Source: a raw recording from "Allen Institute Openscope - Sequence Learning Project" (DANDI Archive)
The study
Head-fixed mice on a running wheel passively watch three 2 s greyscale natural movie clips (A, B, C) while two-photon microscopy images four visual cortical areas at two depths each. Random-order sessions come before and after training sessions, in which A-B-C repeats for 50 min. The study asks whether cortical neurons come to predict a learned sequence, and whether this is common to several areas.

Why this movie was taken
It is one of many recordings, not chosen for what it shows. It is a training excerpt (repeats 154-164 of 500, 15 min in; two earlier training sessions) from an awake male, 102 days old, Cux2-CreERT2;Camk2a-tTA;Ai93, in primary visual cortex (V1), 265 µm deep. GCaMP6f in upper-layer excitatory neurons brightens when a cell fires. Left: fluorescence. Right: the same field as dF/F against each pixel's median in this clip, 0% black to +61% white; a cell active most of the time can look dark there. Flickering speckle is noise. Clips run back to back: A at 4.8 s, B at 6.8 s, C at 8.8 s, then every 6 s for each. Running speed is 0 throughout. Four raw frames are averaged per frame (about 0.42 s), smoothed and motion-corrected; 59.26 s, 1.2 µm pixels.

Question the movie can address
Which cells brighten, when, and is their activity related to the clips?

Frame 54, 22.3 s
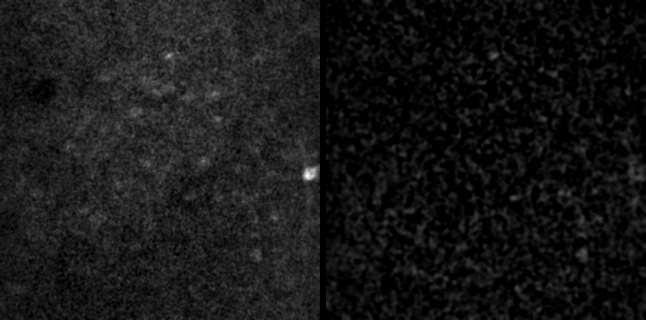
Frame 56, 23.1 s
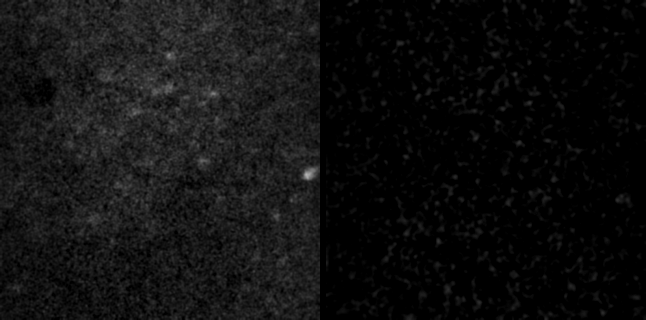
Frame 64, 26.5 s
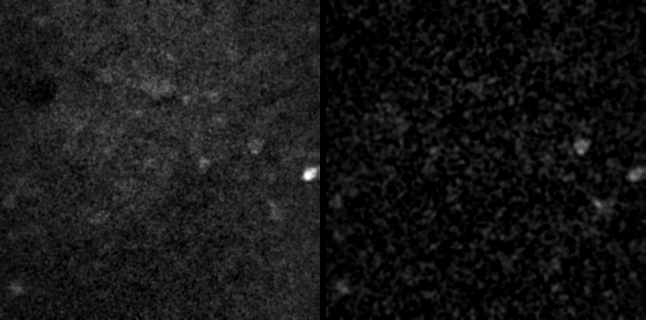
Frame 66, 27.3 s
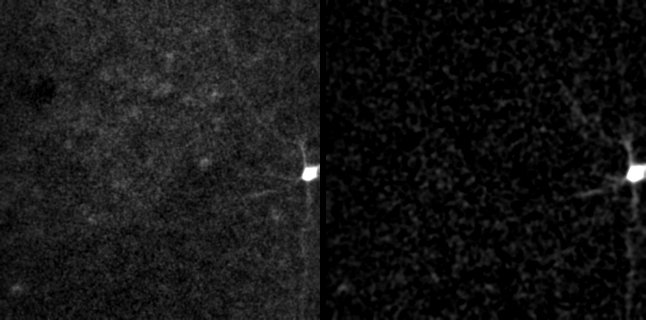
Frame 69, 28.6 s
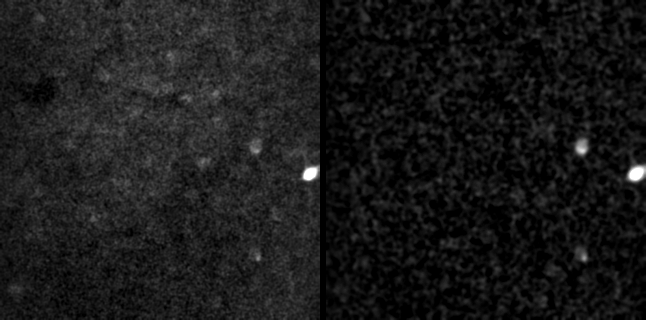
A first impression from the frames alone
One neuron passes through a slow state of excitability, from near-silence to repeated bursting and back, without its neighbours. Frames: the soma is dim in raw fluorescence up to about 14.7 s. It climbs in steps from 15.1 s, bursts at the top of the dF/F scale between 25.2 and 50.4 s, and is dim again at 55.5-57.2 s before a new rise at 58.4-58.8 s. Bursts fall in A, B and C, and no other body keeps this time course. Inference: a change lasting tens of seconds in intrinsic excitability, persistent inward current or a private input, set apart from the brief, sparse firing around it. The return to a low level argues against a dying or permanently calcium-loaded cell, but indicator-related hyperexcitability is still possible.

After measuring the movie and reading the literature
One bright neuron's 40-second spell of strong firing
One unusually bright cell in mouse visual cortex stays nearly quiet for 15 seconds, fires in growing bursts for about 40 seconds without following the film clips, then goes quiet and restarts; in one-minute excerpts from two earlier days the same cell fired only about three times and once, while the mouse ran.

Two tests needed for the first reader's interpretation could not be run: voltage or input recording, and following the cell with pupil and face data through the session. The proposed cause is therefore open. What follows is one episode in one cell, present in one of the three movies that contain that cell.

The observation is real. The cell body is nearly silent for 15 s, steps upward from 15.1 s, bursts strongly from 24.8 to about 53 s, falls to its starting level at 57-58 s and rises again at 58.8 s. Large bursts fill its dendrites, which dim before the soma does. Image drift is at most 0.1 pixel and the field does not brighten. The flat top is partly display clipping; unclipped rim pixels resolve separate bursts. Frame averaging cannot create such an envelope, but the short excerpt prevents any statement about recurrence.

The activity does not follow the film (p 0.96), while the same test finds two of two clip-locked control cells. No other of 101 bodies in this clip has a similar slow swing. The cell is not wholly isolated: its quick changes weakly follow the field (r 0.25), and coincidence with distant cells is inconclusive.

The mouse's earlier excerpts show the same cell, again with the highest resting contrast in its field, firing about three times and once in a minute. The mouse ran then and rested here, but day, session and stimulus order also differ. Among 176 active bodies in the five other movies, 13 have episodes of 10-17 s and none reaches this cell's 21.9 s by the same measure. It is an extreme example, not a routine one.

The evidence on a separate state is mixed. A quiet stretch as empty as the opening is not expected from shuffled inputs, even allowing for choice of window (p 0.001 or less). Yet the inputs are not otherwise more clustered over 10 s than chance (p about 0.2), and a somatic decay of about 2-3 s adds bursts into a continuous-looking signal. Heavy indicator load remains possible given the brightness; nuclear filling, however, was not supported.

No paper for the dataset was found. The nearest known result, PMC6458908, shows slow rate changes, mostly weakly coupled to the population, in single mouse cortical neurons. Persistent firing in layer 2/3 cells is known over seconds in slices (PMC11630621). I read this as a striking case of slow rate fluctuation in a brightly labelled cell, cause unknown.

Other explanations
1. Indicator-related abnormality of a highly expressing cell (about 18%). For: highest resting contrast of all bodies in 3 of 3 sessions (rank 1 of 101, 95, 98; 1.45-1.71 vs 1.30-1.40 for the next); slow decay; GCaMP can disturb calcium dynamics (PMC9699699). Against: returns to baseline, fires sparsely in two earlier excerpts, dendrites intact. Nuclear filling is not supported: the soma has no central dip, but its centre-to-annulus ratio (1.08-1.26) is lower than in nearly all of 29 comparison bodies per session (medians 1.70-1.93). That test is weak, since bodies were picked at bright spots and this soma is large and cut.
2. Arousal or local drive as main cause (a version of the best explanation, about 25% within it). For: r 0.25 with field fluctuations; sparse recordings were during running (about 22-45 cm/s), this one at rest. Against: distant-cell activity does not follow the envelope. Day, depth, session and stimulus order differ too; pupil not supplied.
3. Intrinsic excitability or persistent inward current (about 12%). For: slow envelope large in this cell only; significant on-off contrast. Against: known layer 2/3 plateaus last seconds in slices (PMC11630621); here calcium falls between bursts. The deciding test, intracellular recording, cannot be run.
4. Epileptiform event (<3%): PMC5604087 events are brief and network-wide.
5. Drift, focus or scaling (<2%): checks. Remainder: unknown.

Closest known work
NEAREST: PMC6458908 (opened, passages): spike trains of single neurons in mouse medial prefrontal cortex fluctuate over tens of seconds to minutes, with strength differing between neurons, mostly low slow coherence with the population, and a large arousal component. Same: slow rate change in one cell, weak population coupling. Differs: spikes, prefrontal cortex, many cells, long recordings. Left as new: one calcium example in V1 layer 2/3, silent then bursting, unrelated to clips.
PMC8397750 (opened, passages): V1 layer 2/3 episodes locked to movie clips, gain varying over weeks. This cell is not locked.
PMC11630621 (opened, passages): muscarinic plateaus and persistent firing lasting seconds in layer 2/3 cells; rat prefrontal slices, mechanism measured.
PMC5604087 (opened, passages): epileptiform events in GCaMP6 lines, 1 of 7 Cux2;Camk2a-tTA;Ai93 mice; network-wide and brief.
PMC9699699 (opened, passages): GCaMP broadens calcium oscillations, nuclear accumulation marks side-effects; culture and in vivo.
PMC11076042 (opened, passages): model of excitability fluctuating over hours to days.

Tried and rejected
- Plateau as clipping: rejected (rim pixels). Drift or focus: rejected.
- Four-frame averaging (0.42 s) and smoothing cannot create a 15 s quiet phase or a tens-of-seconds envelope, but hide single spikes and merge bursts. dF/F against each pixel's median makes this often-active cell look darker; raw fluorescence was used. The 59 s excerpt starts and ends arbitrarily, so neither recurrence nor what preceded the quiet start is known. One plane only: no axial profile.
- Clip locking: none, with working controls; dendrite-only p 0.79.
- Complete isolation: weakened by r 0.25; burst coincidence inconclusive.
- My earlier statement that other cells have 19-28 s episodes used 5 s gap bridging. At 2.1 s gaps none exceeds 17.2 s, so 'ordinary' is narrowed to 'extreme case of a known kind'.
- Nuclear filling: claim dropped.
- Clustering of inputs over 10 s: not significant. A script failed midway at; missing parts rerun in a check.

